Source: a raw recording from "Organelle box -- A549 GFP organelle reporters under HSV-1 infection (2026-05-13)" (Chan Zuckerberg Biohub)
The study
Live A549 human lung adenocarcinoma cells, each well carrying one GFP-tagged organelle marker, are filmed uninfected or after addition of mCherry-tagged herpes simplex virus 1 (HSV-1).

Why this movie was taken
It is one of 15 fields from infected well B4 (MOI 3); 9 fields of uninfected well A4 are the control. The collection surveys organelles during infection; nobody chose this field for what it shows. Four panels of one field: top left, GFP-VPS35 (retromer / endosomes), maximum projection; top right, label-free phase, one plane; bottom left, viral mCherry, which fills infected cells, one plane; bottom right, Hoechst (DNA), one plane. Spinning-disk confocal, 0.352 µm per pixel. Eight frames, at 0, 3, 6, 9, 12, 15, 18 and 21 h after virus was added. Limits: cells can move, divide or detach unseen between frames; the GFP projection may not span the whole cell depth; fluorescence is shown at gamma 0.7 with fixed contrast, so the brightest parts can saturate; bleaching, drift and focus are uncorrected. Fields of one well may overlap and are not independent replicates.

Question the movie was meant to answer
Do the VPS35 signal, cell shape, nuclei and viral mCherry change over 21 h after virus addition, and if so when and in which cells?

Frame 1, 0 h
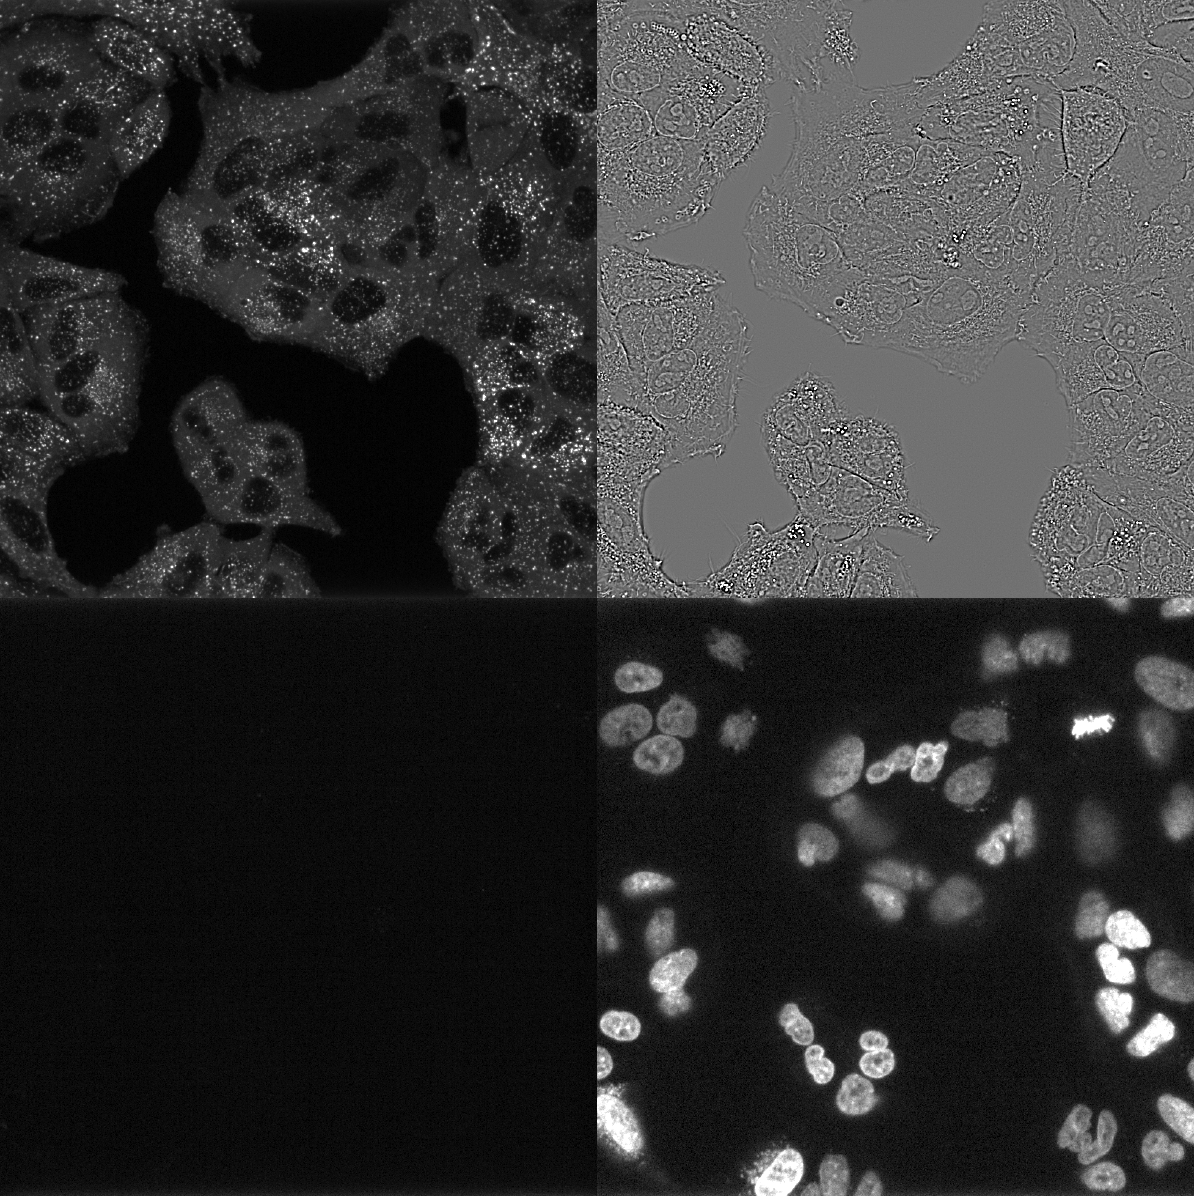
These are A549 lung epithelial cells growing in cohesive islands, with thin lamellae spreading onto bare substrate. VPS35 is the core of retromer, which cycles between cytosol and endosomes, where it sorts cargo away from lysosomes and back to the Golgi or plasma membrane. GFP-VPS35 shows both pools here: discrete endosomal puncta over a dimmer cytosolic haze that spares the nuclei. Puncta are scattered in some cells and crowded beside the nuclei in others, and their brightness varies widely from cell to cell, so each cell must be judged against its own start.

The experiment asks how HSV-1 alters this system. In other work, the virus delivers its genome to the nucleus, replicates there and remodels chromatin and cytoskeleton, while its envelope glycoproteins travel through endosomal membranes that may intersect retromer traffic.

At 0 h the cells look uninfected. mCherry is at background everywhere, as expected before viral gene expression, though this cannot reveal whether particles have already bound or entered. The cells are flat and attached, and one near the upper right holds a compact metaphase plate, so the population is still cycling. Many nuclei are already lobed or multipart, and Hoechst intensity varies, so neither feature alone can later be taken as viral damage.

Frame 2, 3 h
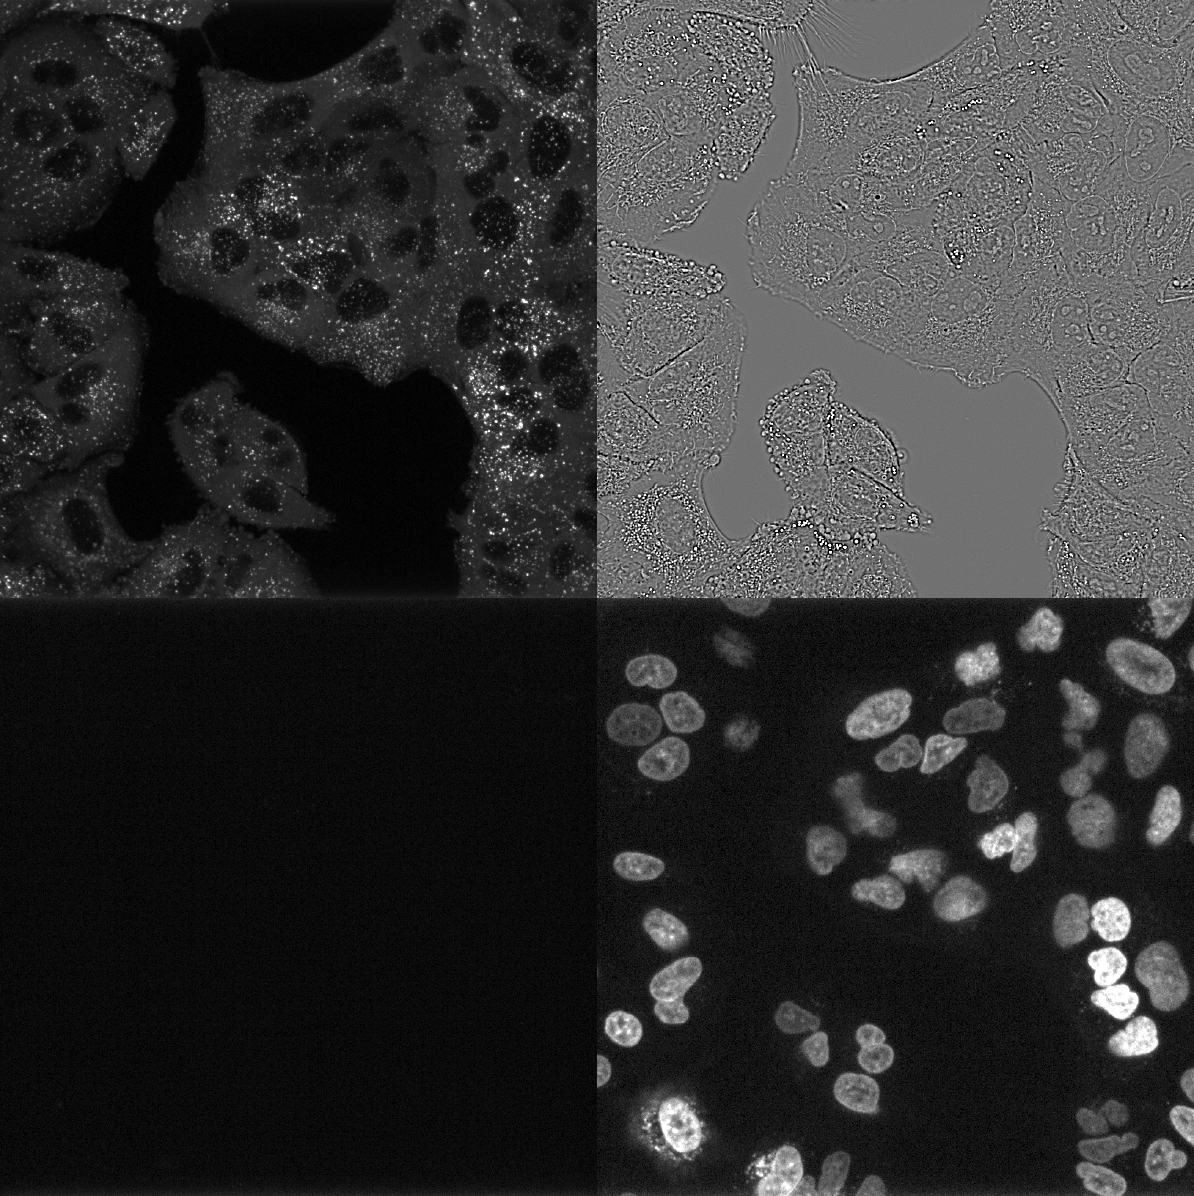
The cells still move and divide like an uninfected epithelium, with no detectable viral gene expression, but their retromer signal has begun to fall. mCherry remains at background in every cell. In other work HSV-1 reaches the nucleus and starts immediate-early transcription within a few hours, so entry may already have happened; the reporter may simply not have accumulated or matured enough to show.

The metaphase cell has left mitosis: its plate is gone, its rounded body has flattened, and two dim, lobed nuclei lie close to that site. They are probably its daughters, though the division itself fell between frames. The islands also keep remodelling their edges. The cell at the top has drawn back, leaving retraction fibres, while a cell at the lower left has moved into the open space.

Bright VPS35 puncta are about a fifth fewer, although the cells cover the same area. The loss is strongest in the left and upper islands and small in the large island's centre and right side, where crowded clusters persist. Uninfected fields keep their number over the same 3 h, so bleaching alone is unlikely; virus entry or the inoculum itself could be responsible. Sharper chromatin texture in several nuclei probably reflects focus.

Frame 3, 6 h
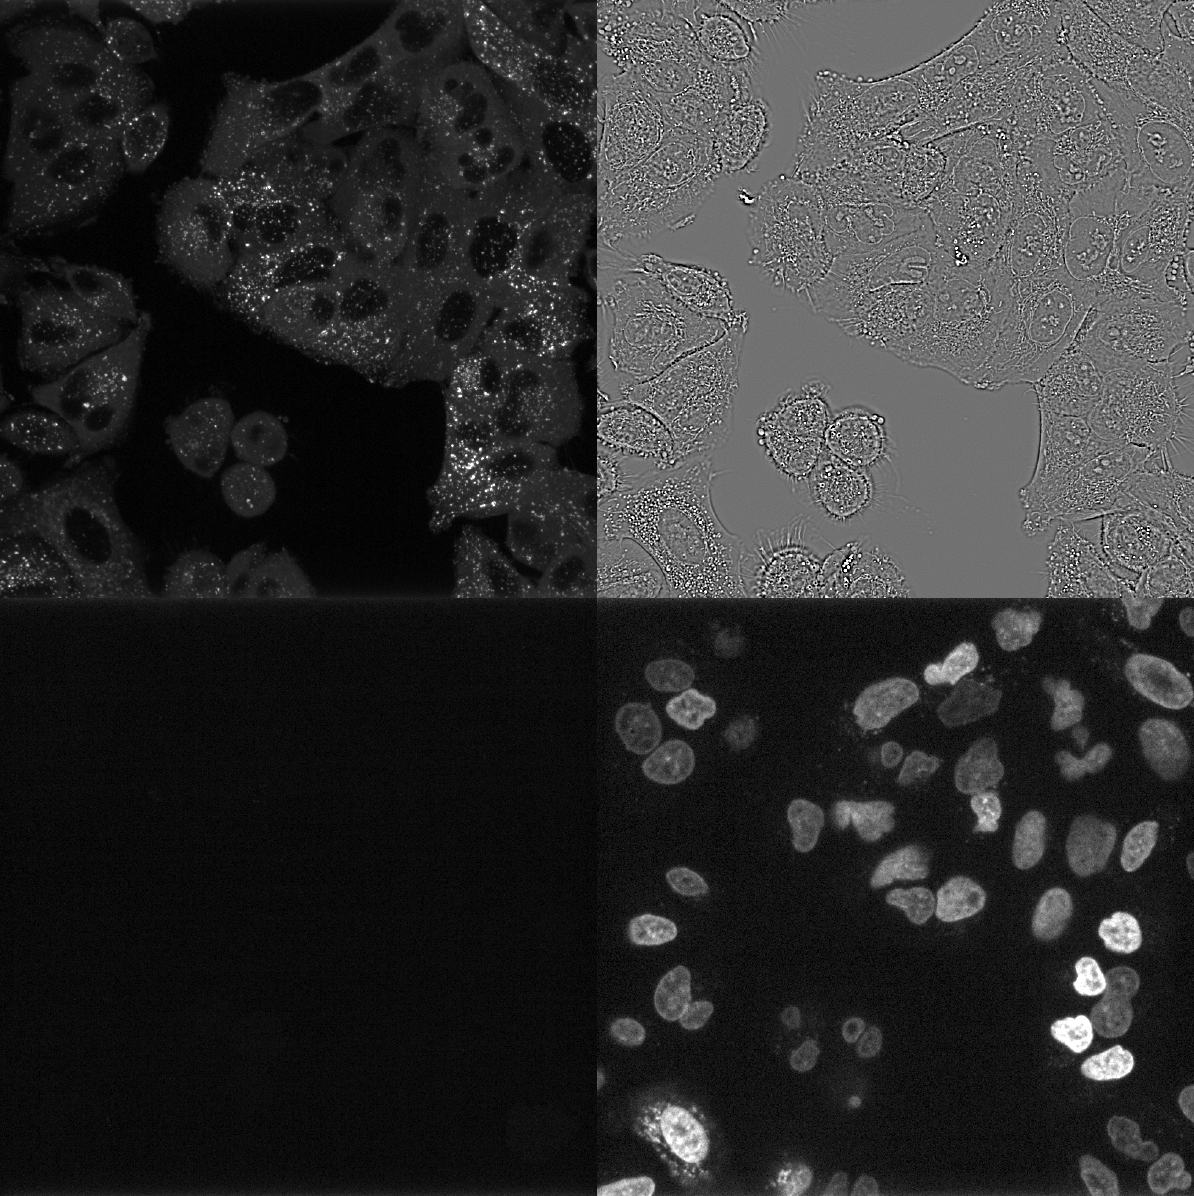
Infection-like cell rounding has begun, and the rounding cells are among the first to make detectable viral protein. The small isolated island, flat and joined at 3 h, has pulled in its lamellae and balled up into three bodies, one of them holding two nuclei; its spread area has fallen by about 40%, and thin retraction fibres remain on the substrate. Cells at the bottom edge and in the left islands are also contracting, while most of the large island stays spread.

mCherry is only just above background in this trio and in one cell beside the lower-right island, so expression has started there but cannot yet be followed elsewhere. Mitosis is an unlikely cause of the rounding: the trio's visible nuclei are small and dim, with no condensed chromosomes, though nuclei may have lifted out of the single Hoechst plane. In other work HSV-1 dismantles actin and adhesions early, and the weak mCherry fits that cause here.

GFP-VPS35 looks more diffuse in the rounded cells, perhaps because thicker cytoplasm blurs puncta. Retromer is dimming more widely, however: bright puncta across the field are nearly half as many as at 0 h, while uninfected fields change little. Clusters persist in parts of the large island.

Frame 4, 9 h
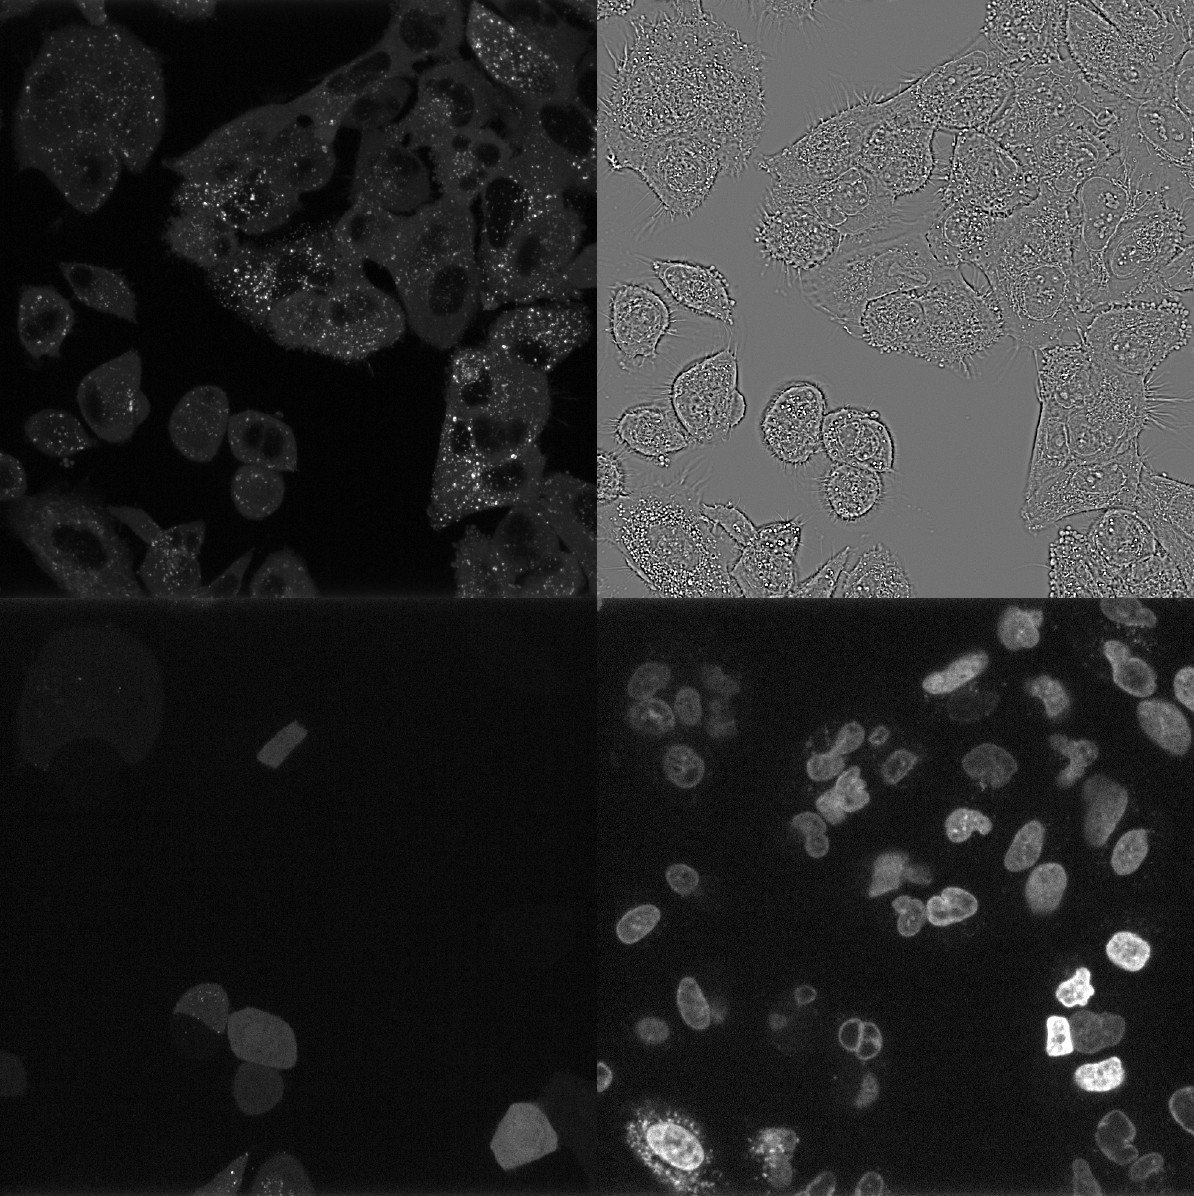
Viral gene expression is now clear, and it confirms infection in the cells that rounded first. mCherry fills most of the balled-up trio; a sharp step shows that its left body is two cells, one bright and one barely positive. mCherry also marks cells at the bottom edge, a compact cell beside the lower-right island and a small cell within the large island. The trio's binucleate cell shows paired nuclei that have swollen and cleared, with Hoechst confined to their rims. In other work, growing viral replication compartments push host chromatin to the nuclear edge (PMC6832731), the likely cause here.

Viral protein is also gathering into foci: mCherry puncta stand out in the trio's brighter left cell and the bottom-edge cells. In the upper-left island, cells that were separate at 6 h now form one smooth mass with faint, continuous mCherry, except for a dimmer neighbour kept apart by a sharp edge. This suggests fusion of the rest, though tight packing is possible. The left-hand islands have broken into retracted, mostly mCherry-negative cells, so contraction can precede clear reporter.

One intensely Hoechst-stained cell in the lower-right island carries very weak mCherry with a filled nucleus. Retromer keeps dimming across the field; positive cells hold fine VPS35 puncta, while bright clusters remain in the large island, whose cells are pulling apart.

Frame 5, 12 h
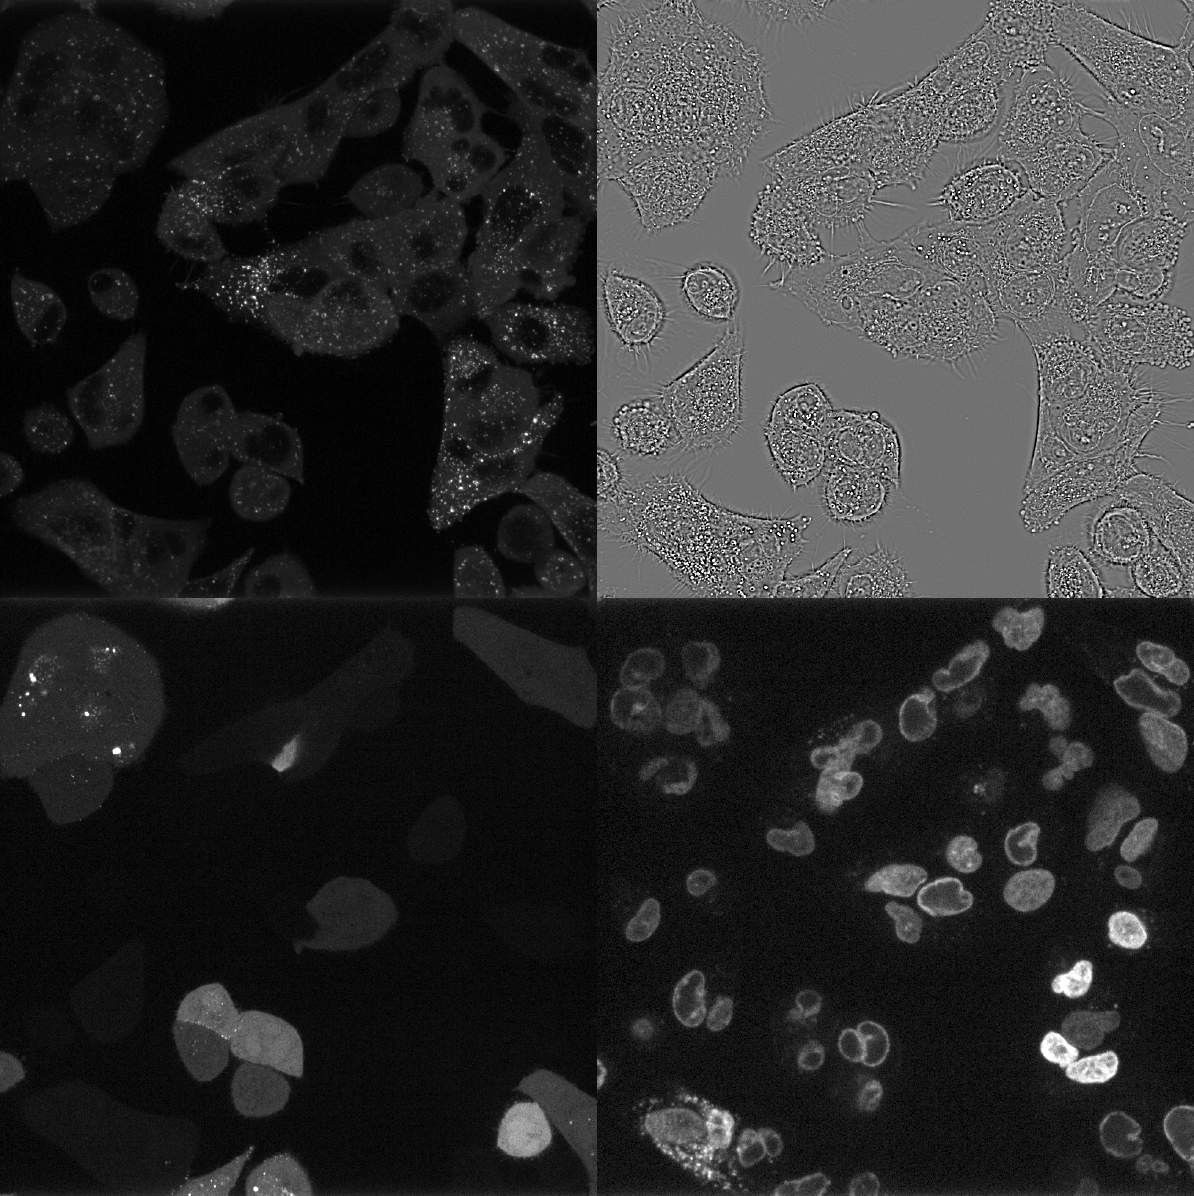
Infection is now spreading visibly through the large island, and viral expression and nuclear remodelling are advancing together. About half of the cell area is mCherry-positive, up from a fifth at 9 h. New positive cells appear in the island's centre, along its upper arm and at its upper right corner, and several of their nuclei have shifted from evenly stained to hollow, with Hoechst pushed to the rim. These nuclei were ordinary 3 h ago, so replication compartments are probably expanding quickly. The lower-right island's cells, mostly mCherry-negative and one very weakly positive, keep filled, intensely stained nuclei.

Adhesion is failing too: the island has split, and a cell in the gap has balled up while still mCherry-negative.

The upper-left mass carries even mCherry around several nuclei, strengthening the case for fusion, and bright mCherry foci now crowd around those nuclei. Puncta also line the contact between the two left-hand trio cells; they may be assembling or released virus, or protein aggregates. At the lower left, neighbouring cells now form one continuous body with gathered nuclei, probably another fusion.

The brightest VPS35 clusters remain in mCherry-negative or barely positive cells, while clearly positive cells hold finer, dimmer puncta, though starting differences prevent attributing this to virus.

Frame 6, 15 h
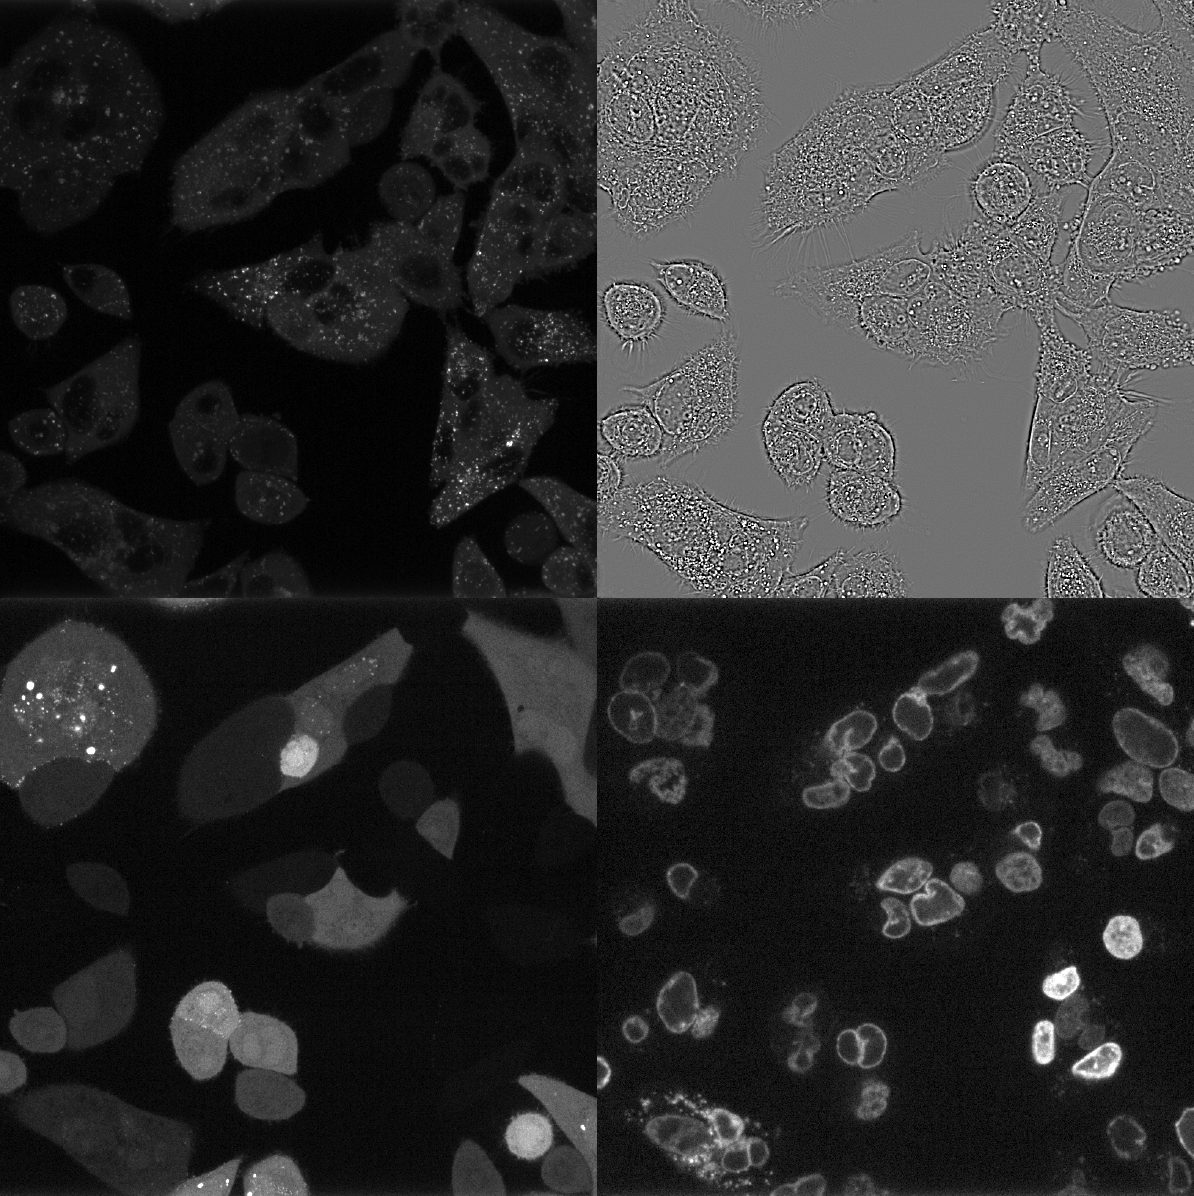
About three-quarters of the cell area is now mCherry-positive, and fusion appears to be reorganising the islands. The cell in the gap that rounded while mCherry-negative is now positive, as is a contracted left-hand cell that was near background at 12 h, so contraction can precede the clear reporter by hours. One rounded cell there remains negative.

In the upper arm, separate cells at its lower end have become one smooth body with even, faint mCherry around clustered, rim-stained nuclei, probably a syncytium. The upper-right cells may be fusing too. Fusion is selective, however: sharp mCherry steps persist inside the arm and below the upper-left mass, showing intact membranes between infected neighbours. mCherry puncta have appeared around nuclei in the arm's brighter upper half, as they did earlier in the upper-left mass.

Dense VPS35 clusters at the central island's tip and the arm's lower end have thinned as mCherry appeared. In the lower-right island two faintly positive cells still hold bright puncta, so weak viral expression does not by itself clear them. The cytosolic haze has dimmed along with the puncta. This fits a falling level of tagged retromer better than its release from endosomes into cytosol, though fusion and cell movement could contribute; bleaching explains only part, because uninfected fields dim far less.

